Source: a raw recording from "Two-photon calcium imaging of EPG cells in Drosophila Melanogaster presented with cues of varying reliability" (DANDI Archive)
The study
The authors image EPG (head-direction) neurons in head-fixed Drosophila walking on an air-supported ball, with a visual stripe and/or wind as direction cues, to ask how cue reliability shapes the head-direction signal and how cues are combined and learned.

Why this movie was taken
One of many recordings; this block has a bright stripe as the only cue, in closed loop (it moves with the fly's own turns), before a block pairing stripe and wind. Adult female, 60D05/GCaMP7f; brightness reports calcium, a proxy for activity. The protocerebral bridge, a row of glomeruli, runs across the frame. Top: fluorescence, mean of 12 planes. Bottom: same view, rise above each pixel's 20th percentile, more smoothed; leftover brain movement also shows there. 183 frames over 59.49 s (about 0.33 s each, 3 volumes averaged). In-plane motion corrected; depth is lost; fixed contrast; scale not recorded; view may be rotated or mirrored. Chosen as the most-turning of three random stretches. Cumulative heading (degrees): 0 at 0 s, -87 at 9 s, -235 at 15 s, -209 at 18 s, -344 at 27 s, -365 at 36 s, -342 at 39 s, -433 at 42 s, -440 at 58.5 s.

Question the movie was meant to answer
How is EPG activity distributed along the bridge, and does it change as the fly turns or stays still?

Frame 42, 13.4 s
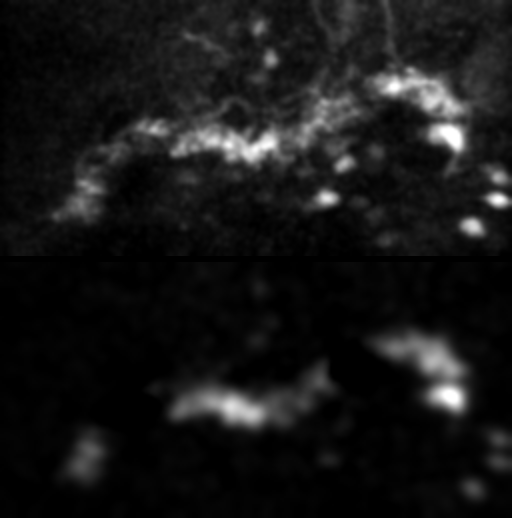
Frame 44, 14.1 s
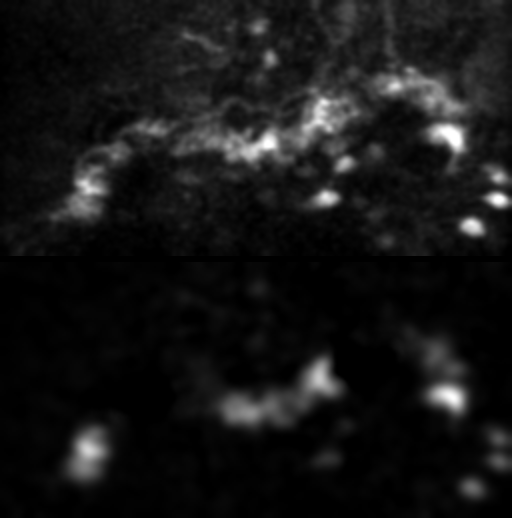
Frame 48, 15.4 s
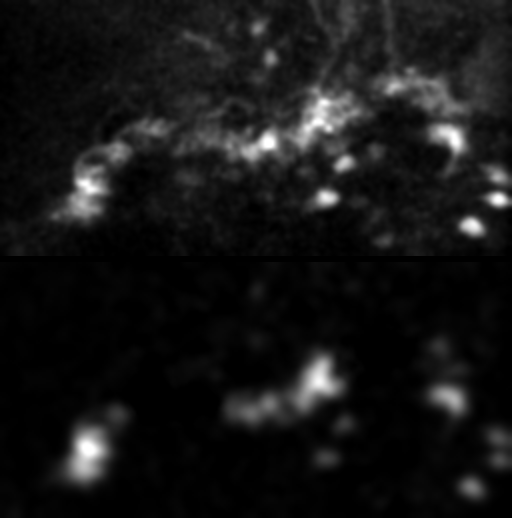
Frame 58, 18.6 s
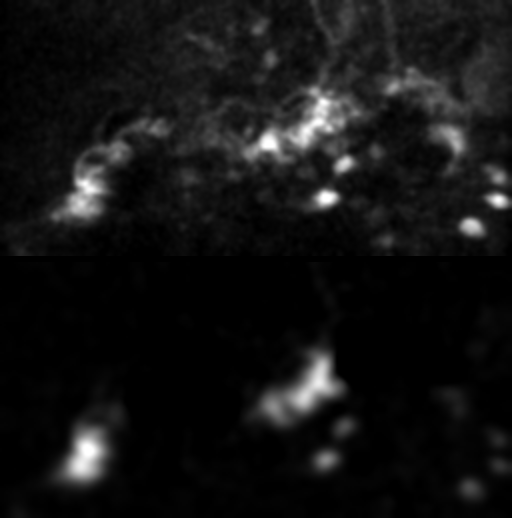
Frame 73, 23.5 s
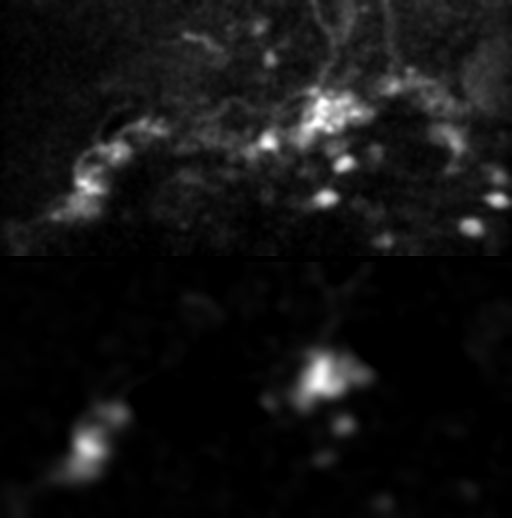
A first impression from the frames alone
The compass ran ahead, was not corrected while turning was small, and regained register by under-rotating in the next turn. Seen: the bump crossed the seam quickly at 13.1-14.1 s, then kept its place to 18.6 s while recorded heading stayed between about -198 and -235 degrees, including a return to -209. From 18 to 27 s the fly turned about 135 degrees but the bump moved less than two glomeruli. The starting pattern was back at 33-37 s, near one full turn. Established: visual ring neurons can anchor EPGs to a stripe. Inference: visual correction may act mainly by changing the gain of later movement rather than by dragging a stationary bump back. The stripe may also have been out of effective view, since its position is not given. Glomerulus counting near the seam can exaggerate the lead: the outermost glomerulus can share its phase with an inner one, so 45 degrees per step may overcount there.

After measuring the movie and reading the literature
Fly compass briefly ran ahead of heading
In one walking fly the brain's compass signal jumped about 97 degrees ahead of the recorded heading and then came back into line as it moved too little in the next turn, but one such event cannot show how the fly corrects its compass, and an uneven map or ordinary tracking error could explain it.

What cannot be tested comes first. The proposal that vision corrects the compass by changing the gain of later movement needs stripe azimuth, frame-rate heading and a stripe-off comparison; none is available, and there is one event in one fly. My own alternative, a fixed uneven map, also failed one test: at the same heading (about -50) the bump sat at 142 degrees on the first lap and 221 on the second.

EPG neurons carry two copies of one heading bump along the protocerebral bridge. The movement the first reader described is mostly real. The bump jumped from 270 to 351 degrees between 13.1 and 14.1 s, advancing about 118 degrees from 12 to 15 s for a turn of 85-88. It then moved only 69 degrees during the next 135 of turning, and the starting pattern was back near one full turn. The lead grew by about 97 degrees and returned, under three of three left/right maps. But the bump crept forward in the pause, the fly turned back 26 degrees without the bump following, and a lead of 58 degrees relative to the start was present again at 45-59 s.

A later recording of the same fly gives a partial repeat: 135 degrees of bump for 112 of turning across the seam, then 86 for 130. Its curve predicts the main movie to 14-18 degrees at a 0.6 s lag, against 30-35 for unit gain, and only 1-5% of shuffled curves do as well. With no lag that advantage disappears against shuffles, and the reverse prediction succeeds with one normalisation and fails with the other. No such course was shown in four movies of two other flies, two of which could not be decoded.

I therefore split the explanation: an uneven position-to-heading relation in this fly as main cause, about 45%; ordinary integration error or a sticky bump with later correction, about 40%. For the latter, two of five reversals were not followed. Gain-type visual correction is about 5% and cannot be separated from ordinary correction. Merging of medial glomeruli by the plane average could produce part of the unevenness, though not the visible jump.

Drift and mismatch of this compass are known. The source paper measures offset spread but, in passages read, not this course. The connectome paper notes a possible discontinuity where the seam lies, and modelling work discusses weak tracking at low speed. What remains is a weak lead to test in full recordings.

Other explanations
(a) Ordinary self-motion integration error or a sticky bump, with later visual correction: about 40%. For: 2 of 5 reversals not followed; lap mismatch of 79 deg at one heading. Against: a partial same-place repeat in the later clip.

(b) The first reader's idea that vision corrects by changing the gain of later movement rather than dragging a resting bump: about 5%. One event; no stripe azimuth, no stripe-off control, no still period with an independently known error. Flat or slow phase in still periods (0.09 deg/s post 15-29 s, 0.7 deg/s main 27.6-31.2 s) is therefore not evidence for it. The lead of +58 deg relative to start at 45-59 s shows register was not kept. It cannot be separated from (a).

(c) Speed-dependent gain: about 5%. Main gain 1.22, 0.44, 0.95 for steps of 5-15, 15-30, 30-60 deg; post 1.19, 2.65, 0.63. The clips disagree.

(d) Calcium lag or clock offset alone: under 5%. Velocity correlation peaks broadly at about 0.3-0.6 s and the lead survives 0-1 s. The cross-movie fit does depend on this lag.

(e) Wrong seam counting alone: under 5%; three maps agree. Overlapping medial glomeruli in the 12-plane mean could still create part of the uneven map.

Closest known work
Nearest: PMC5440168 (opened): EPG bump tracks heading in the fly with drift and larger slow shifts, citing Seelig & Jayaraman 2015. Same kind of mismatch; the example read is in darkness, here a bright stripe is on. What is left as new is only a possible same-place fast-then-slow course in 2 clips of one fly.

PMC12321575 (opened): same dataset; offset spread measured, no time course at the seam in the passages read.

PMC9477501 (opened, passages): a potential discontinuity at bridge glomeruli 1 and 8 bridged by EPGt cells, and nonuniform EPG distribution at the base of the ellipsoid body. Likely the same place; anatomy only.

PMC9286743 (opened): model with gain loss at low speed and quasi-discrete states, citing flat bump velocity below 60 deg/s in flies. Like the unfollowed slow reversals.

PMC12724720 (opened): bump lags heading by 200 ms; consistent offset with a cue, variable in darkness.

PMC9729112 (opened, passages): dopamine and plasticity during turns, not moment-to-moment correction.

PMC11065082 (not opened, abstract only): theory of gain recalibration in bump networks.

PMC4704792 (tried, not in the open collection).

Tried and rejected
Uniform-position phase with periods 115-130: same lead, period-sensitive. Lag as the full explanation: rejected. Speed-dependent gain: clips disagree. Purely static map: contradicted by the lap comparison; my earlier statement that both laps support it compared only heading about -80. Reverse transfer: mixed. Pooling across flies: fly 38 stripe clips undecodable. 

Could the processing make it? The fast jump itself is visible in frames 39-48 in both copies. The 12-plane mean can merge medial glomeruli and so bend the phase map; 3-volume averaging (0.33 s) is too short to make a 10 s lead; 1.5 s heading samples blur crossing times; a 60 s excerpt gives one complete loop and was chosen for most turning. Baselines are per clip. Glomerulus labels are inferred.

